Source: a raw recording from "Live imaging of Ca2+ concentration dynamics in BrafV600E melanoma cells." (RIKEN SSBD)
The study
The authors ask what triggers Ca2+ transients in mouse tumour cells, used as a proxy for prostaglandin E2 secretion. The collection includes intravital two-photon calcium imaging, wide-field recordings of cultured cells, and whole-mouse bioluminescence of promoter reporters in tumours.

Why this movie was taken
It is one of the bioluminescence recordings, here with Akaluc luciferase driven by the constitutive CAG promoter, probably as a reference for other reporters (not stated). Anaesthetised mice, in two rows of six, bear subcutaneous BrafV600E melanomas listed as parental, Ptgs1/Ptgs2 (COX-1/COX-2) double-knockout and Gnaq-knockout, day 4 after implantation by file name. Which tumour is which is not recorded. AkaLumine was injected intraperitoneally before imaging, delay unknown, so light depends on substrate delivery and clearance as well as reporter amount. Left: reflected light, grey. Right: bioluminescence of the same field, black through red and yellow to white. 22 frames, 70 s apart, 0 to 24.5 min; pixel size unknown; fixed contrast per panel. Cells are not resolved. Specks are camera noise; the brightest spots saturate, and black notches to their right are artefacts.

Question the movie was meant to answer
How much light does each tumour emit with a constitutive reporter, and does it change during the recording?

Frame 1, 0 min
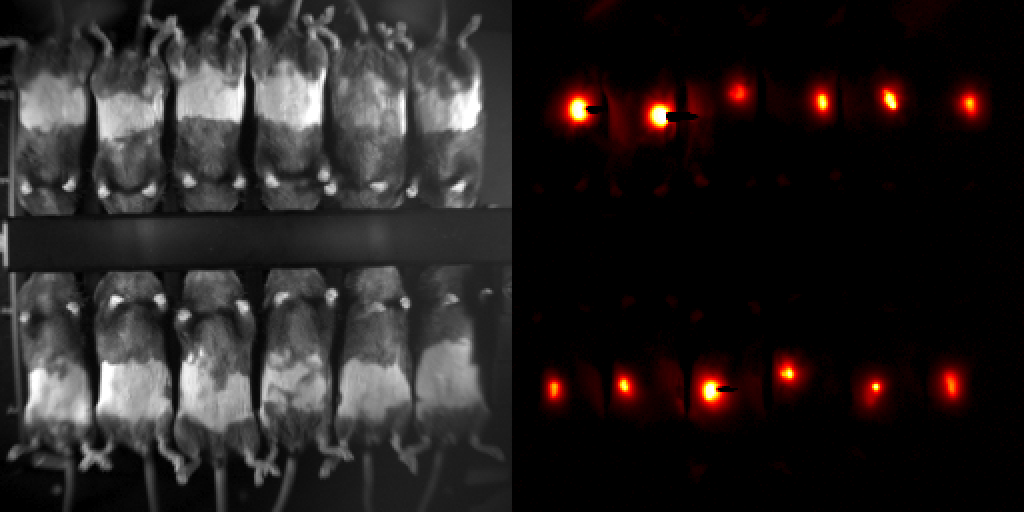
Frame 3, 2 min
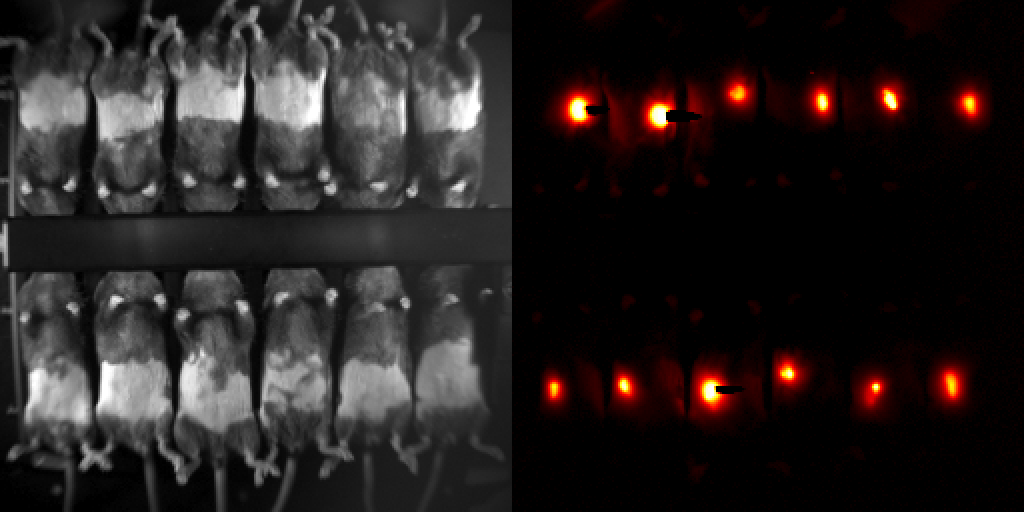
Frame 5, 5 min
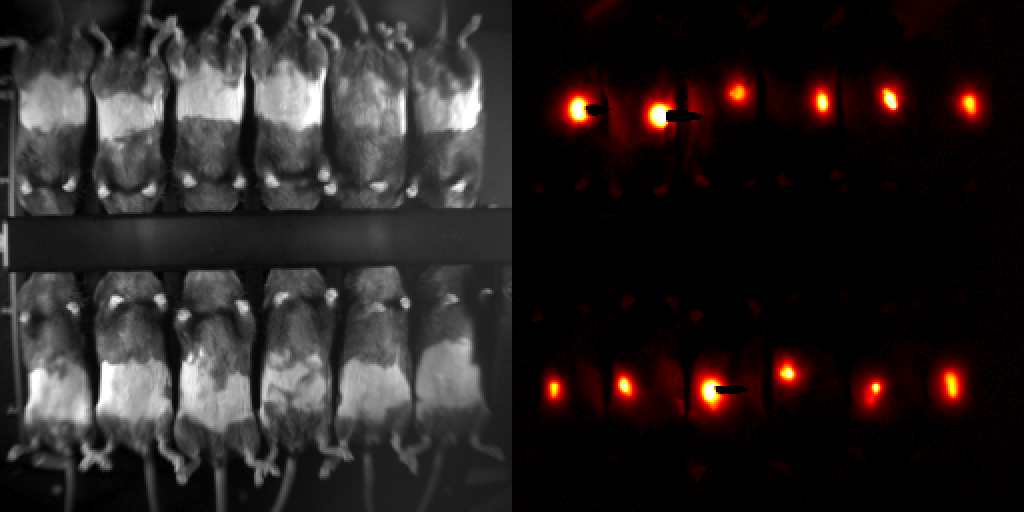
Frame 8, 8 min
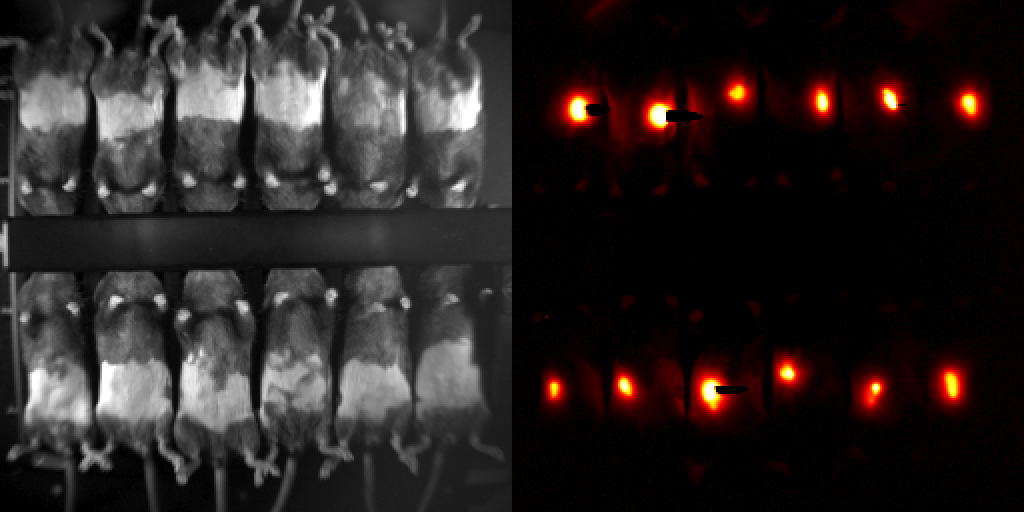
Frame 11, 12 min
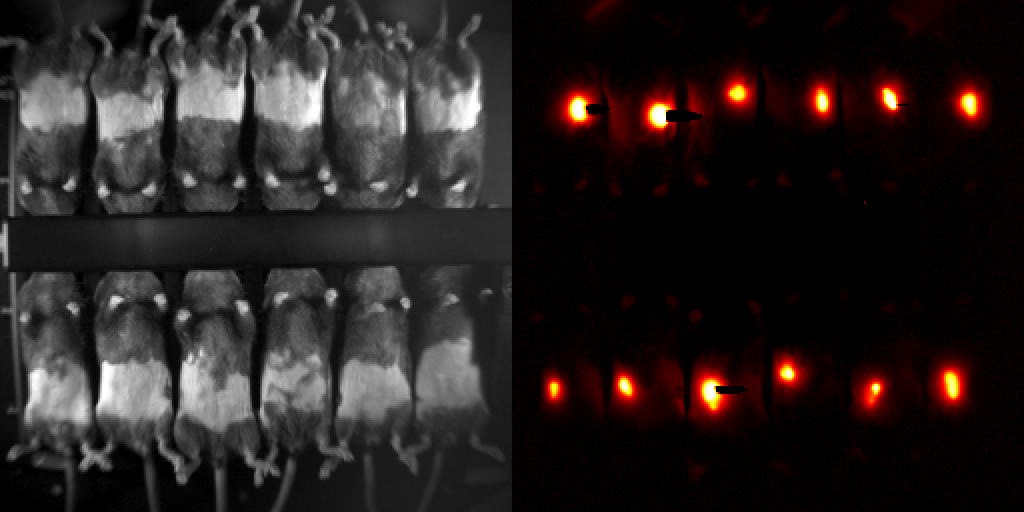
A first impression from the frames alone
Two parts of one graft brighten by different factors, so a compact focus becomes an oblique streak. Frames: at 0 min there is a small bright core with a faint limb on its tail side. By about 13 min the limb is nearly as strong as the core, and it stays so. By the earlier reading the limb gains about eightfold, while the unclipped flank of the core only doubles, so a common change in substrate or camera gain does not explain it. Known: light depends on local substrate, oxygen, ATP and enzyme, and young grafts can be unevenly vascularised. Inference: the limb is probably a later-supplied region, perhaps less perfused or deeper. Growth or new Akaluc synthesis is too slow. Clipping of the core exaggerates the visual effect but does not create the limb's own rise.

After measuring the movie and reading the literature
One part of a tumour lights up late
In one four-day-old mouse melanoma graft the tail-side part brightens about six-fold in 25 minutes while light beside its head-side core only about doubles; uneven arrival of the injected light-making substrate is the likeliest but untested cause.

No test of cause is possible here: there is no perfusion, oxygen, depth or tissue measurement, and only display values rather than raw counts. What is seen is this. In one day-4 melanoma graft (fifth mouse, lower row) a faint tailward limb rises about 6.35-fold in 25 min, while unclipped light beside the head-side core rises 1.85- to 2.4-fold. The core itself clips from frame 2, so its rise is unknown. Limb and upper core flank start equally bright and then diverge, which excludes weak-signal noise. The exact factor depends on the display conversion, from 2.5 against 1.4-1.5 with no squaring to 9.2 against 2.1-2.9 with a steeper curve, but the limb always rises more. The mouse shifts about 0.3 pixel, worth 5%.

The first reading needs two corrections. The limb does not nearly equal the core; square-root display and clipping make it seem so. Nor does it stay steady: it falls by 27% twice in 70 s and by about 40% over two intervals.

Counted by one rule, 8 of 24 grafts have a coherent part rising at least twice as much as the rest, 4 of 12 in each movie; only 3 of 24 reach threefold, and 16 of 24 show nothing by this rule. In the longer day-5 movie the latest-rising pixels keep more light at the end in 11 of 12 grafts and peak later in 9 of 12. Slow filling and slow emptying fit weak exchange with blood, though choosing the fastest-rising pixels favours a later peak, and day-5 B4 shows no difference in timing while B6 reverses in retention. I infer late AkaLumine delivery to the limb, about 70%.

I had proposed that late-filling parts also flicker through unstable flow or oxygen. The check went mostly against this as a general rule: late parts are noisier in 14 of 24 grafts (p 0.18), the cross-graft link is 0.40 (p 0.057) once brightness is allowed for, and graft B6 fills late yet is steady. It remains possible for this graft, since light can follow blood supply within 2 min, but breathing or twitching within an exposure is not excluded.

The nearest paper opened, PMC2910476, ties slow whole-graft kinetics soon after implantation to immature vessels. What remains new is the difference between two parts of one graft, a modest extension. The likely source, Konishi et al. 2021 (cited), could not be read. In practice, a graft's shape measured at one early time can miss a part that is still dark.

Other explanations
1. Unstable oxygen, ATP or blood flow in the limb, in addition to late substrate: about 20-25%. For: 27% falls in 70 s not shared with the other 11 grafts (residual r -0.17 to 0.32); a tourniquet and its release changed light within 2 min in published work. Against: the late part is noisier than the early part in only 14 of 24 grafts (Wilcoxon p 0.18) and in 5 of 8 two-part grafts. The link between late filling and fluctuation over frames 9-22 is 0.58, but 0.40 (p 0.057) after allowing for brightness, and 0.42 (p 0.17) in the day-5 movie alone. B6 here rises 4.5x and is steady; T3 is unsteady in both parts.
2. Breathing or twitching within an exposure changes optical coupling: about 15% for the fluctuation, untestable at 70 s; below 3% for the sixfold rise.
3. Clipping, gamma or scattered core light: below 3% for the differential rise. They do create the impression that the limb nearly equals the core.
4. Different depth alone: below 3%; a fixed depth scales brightness but not its fold change (inference).
5. Growth or new Akaluc in 25 min: below 2%, too slow (established knowledge).
6. Different genotype or clones in the two parts: cannot be tested, genotype not recorded.

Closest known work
Nearest: PMC2910476 (passages read). Sequential imaging of subcutaneous HCT116-Luc grafts; time to peak is longer early after implantation and the authors speculate that vessels are insufficient. Same: slow filling of young grafts. Differs: whole-graft region, D-luciferin given subcutaneously. Left as new: only that two parts of one graft can differ in this way, seen with Akaluc.
PMC3723249 (passages read): hypoxia lowers bioluminescence; tourniquet and release change it within 2 min. Differs: imposed ischaemia, whole tumour.
PMC8507561 (passages read): dynamic bioluminescence as a measure of vascular shutdown; spatial heterogeneity shown by optoacoustic imaging, not bioluminescence, in passages read.
PMC3460997 (passages read): luciferin time course as a measure of vascular patency, with power Doppler.
PMC4647875 (passages read): spontaneous tumour oxygenation fluctuations by MRI; mostly tens of minutes, slower than the limb's falls.
PMC8803776 (passages read): AkaLumine given intraperitoneally to mice with intravenously injected Akaluc cells; kinetics differ from subcutaneous dosing.
PMC3427339 (opened, search words found no match): dynamic bioluminescence after a vascular-disrupting agent, abstract only.

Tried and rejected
Rejected as causes of the differential rise: display exponent and offset, saturation, frame-to-frame shift, scattered core light (mirror position only 0.004-0.010). Camera gain is rejected for the fluctuation (T1 and T2 change by 1-2% per frame). 
My own claim withdrawn: that fluctuation grows with lateness across grafts (Spearman 0.74). It was confounded by brightness and steep early rise; over frames 9-22 with brightness allowed for it is 0.40, p 0.057, and the within-graft test fails. 
Two-component factorisation: core component fell to zero at some frames because clipped pixels were left out, not used. Early hand-picked point comparison included pixels in camera notches and was replaced by checks. First crop missed the graft centre, repeated in a check.

